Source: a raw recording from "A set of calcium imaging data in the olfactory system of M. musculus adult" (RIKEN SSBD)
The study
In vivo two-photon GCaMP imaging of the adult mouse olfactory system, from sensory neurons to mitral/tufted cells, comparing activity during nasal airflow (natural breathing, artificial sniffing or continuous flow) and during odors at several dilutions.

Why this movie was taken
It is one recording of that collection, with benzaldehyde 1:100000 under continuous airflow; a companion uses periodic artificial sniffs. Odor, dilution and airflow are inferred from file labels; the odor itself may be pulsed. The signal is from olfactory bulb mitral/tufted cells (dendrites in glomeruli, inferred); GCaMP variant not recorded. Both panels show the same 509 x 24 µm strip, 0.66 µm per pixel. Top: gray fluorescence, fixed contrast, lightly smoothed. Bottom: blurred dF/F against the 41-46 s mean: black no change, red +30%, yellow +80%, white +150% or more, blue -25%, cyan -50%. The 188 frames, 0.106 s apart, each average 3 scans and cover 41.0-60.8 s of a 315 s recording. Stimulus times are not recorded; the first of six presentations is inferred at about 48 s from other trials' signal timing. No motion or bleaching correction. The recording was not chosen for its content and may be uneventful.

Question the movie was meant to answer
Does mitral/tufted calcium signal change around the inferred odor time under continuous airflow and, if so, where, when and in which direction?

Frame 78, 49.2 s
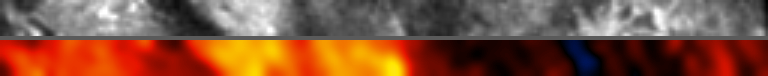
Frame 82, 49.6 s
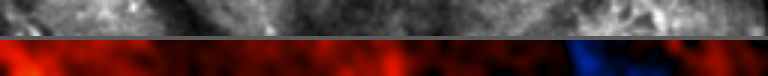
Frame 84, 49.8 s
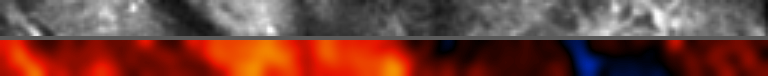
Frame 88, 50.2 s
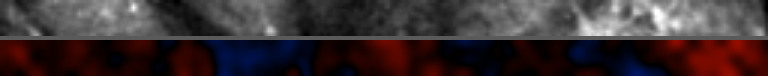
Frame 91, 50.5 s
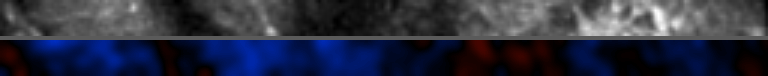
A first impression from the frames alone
Under continuous airflow the probable odor response comes as two brief volleys about 0.6 s apart, scaled down similarly at every site, then stops. Seen: calcium peaks at about 49.3 s and again at 49.9 s, almost simultaneously in separate glomeruli. The second peak is roughly 60-75% of the first at each site, and no third strong volley follows. Continuous flow should remove inhalation timing. The notes report the same peak times in the companion with sniffs every 0.6 s, while no comparable rhythm is evident here before the odor. Inference: a pulse-like odor supply, residual nasal flow modulation, or circuit-wide bursting with adaptation could set this timing. The similar scaling across sites favours a common upstream drive over independent glomerular oscillators.

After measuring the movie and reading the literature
Two-beat odor response probably follows the odor supply
In one recording with steady air through the nose, five measured spots of a mouse's smell center brightened twice, about 0.6 seconds apart, at nearly the same moments as in one companion recording with rhythmic artificial sniffs, so the beat probably comes from how the odor was delivered, although no record of the delivery exists to prove it.

The decisive test, a record of odor concentration, valves or nasal flow, cannot be run, and only one of six presentations is in each file. What follows about cause is inference.

Seen: five of seven regions drawn across the strip show two calcium peaks at about 49.3 and 49.9 s, then nothing above 0.7 SD in the next cycle. The same detector finds no other such pair in the excerpt. Motion is at most 0.25 of an enlarged pixel and no greater during odor; averaging three scans could not create two peaks 0.6 s apart. Four of the five regions adjoin and may share stray light, and A's second peak is no larger than one spontaneous event there. The mesh edge dims instead. So the two-peak response is real but not strip-wide.

What sets the beat? In clean air, continuous flow leaves no 0.6 s rhythm at seven of seven regions, while artificial sniffing gives one at seven of seven. This agrees with field-potential work in rats under continuous nasal flow. Yet with odor, second peaks in the two files agree within 0.022 s and first peaks within 0.088 s at five of five sites. The interval averages 0.615 s, against a fitted sniff period of 0.60 s. Both files show two odor peaks and no third odor-sized one. A shared stimulus clock explains this without coincidence, and the record warns that the odor may be pulsed. I put pulsed odor at about 75%. Flow modulation revealed only with odor remains the chief rival; a circuit rebound after a steady step is unlikely but not excluded.

The first reader listed pulse-like supply among the options and favoured a common upstream drive. The timing fits that. The scaling argument is weaker: a common second-to-first ratio is acceptable here (p = 0.47) but rejected in the companion (p = 0.0007), where the far site falls from the highest ratio to the lowest. Allowing for indicator decay also spreads the values. Why the second peak is smaller is untested: adaptation, inhibition and a weaker second pulse all remain.

The source paper was not read. It is probably Iwata and colleagues 2017, known here only as a citation. The nearest paper opened shows mitral/tufted cells following odor fluctuations at 2-20 Hz under constant total airflow. Plume following in glomerular calcium is also known. If pulsed odor is the cause, what remains is one further example under imposed continuous flow. The finding is ordinary; the other five presentations and a concentration trace would settle it.

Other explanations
1. Steady odor supply with residual 0.6 s flow modulation (about 13%). For: same interval. Against: no off-odor rhythm at 7 of 7 sites; the small component at C peaks 0.21-0.29 s after the odor-peak phase in four of five usable segments. Modulation that appears only with odor is not excluded.

2. Circuit rebound or burst after an odor step (about 8%). For: near-synchronous sites, weaker second peak; no test here excludes it. Against: it must reproduce the companion's times and the two-cycle stop by chance.

3. Natural breathing or chest movement (about 3%). Against: off-odor site correlations at or below 0.45 versus 0.65-0.92 in the companion. No breathing trace.

4. Motion, focus, frame or display artefact (about 1%). Against: checks. Noted against: in the companion, horizontal shift of the right-hand structure correlates with the sniff rhythm at B and C (r = -0.52, -0.51), so a little movement or intensity-driven registration error may ride on its baseline rhythm; shifts stay at most 0.4 enlarged pixel. In the main movie these correlations are -0.03.

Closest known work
Nearest: PMC9145232 (opened, passages): mouse mitral/tufted cells follow odor fluctuations at 2 to 20 Hz while blank valves keep total airflow constant. Same: fluctuating odor can pace the cells. Differs: electrophysiology, natural breathing, measured odor concentration. Left as new if the present reading is right: only an example with calcium imaging and imposed continuous nasal flow.
PMC8127944 (opened, passages): mitral/tufted GCaMP6f in glomeruli follows plume concentration. Differs: wide-field, awake, no imposed continuous flow.
PMC3027679 (opened, passages): in rats, continuous clean nasal airflow produced no slow bulb rhythm (27 trials, 3 rats). Same: no off-odor rhythm. Differs: field potentials.
PMC7378796 (opened, passages): sniff locking visible in GCaMP6f. Differs: natural breathing.
PMC6597857 (opened, passages): artificial inhalations spaced to minimise adaptation; method only.
PMC4585128 (not opened; abstract): habituation after 30 s of odor; far slower.

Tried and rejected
- Motion: registration on the right-hand structure and on the whole strip; no excess shift at the odor frames in the main movie.
- Repeated frames: none. Saturation: mild, site B.
- Noise: off-odor double-peak scan, none found in either movie.
- Residual 0.6 s rhythm in clean air: none at 7 of 7 sites, with a positive control; phase of C's small component checked.
- Equal scaling as a rule: holds here (p = 0.47) but fails in the companion (p = 0.0007), where F drops from the highest ratio (0.79) to the lowest (0.55).
- Indicator decay: removing 0.15-0.4 s decay lowers second-to-first drive to 0.36-0.85 and spreads the sites; the true decay is unknown.
- Excerpting and averaging: each frame averages 3 scans and the display is blurred, which smooths the trough and limits timing to a fraction of 0.106 s but cannot split one response into two at 0.6 s. The baseline window (41-46 s) contains a transient at A, which slightly lowers A's dF/F but not its two-peak shape. The six-presentation recording is cut to one, so consistency is unknown.

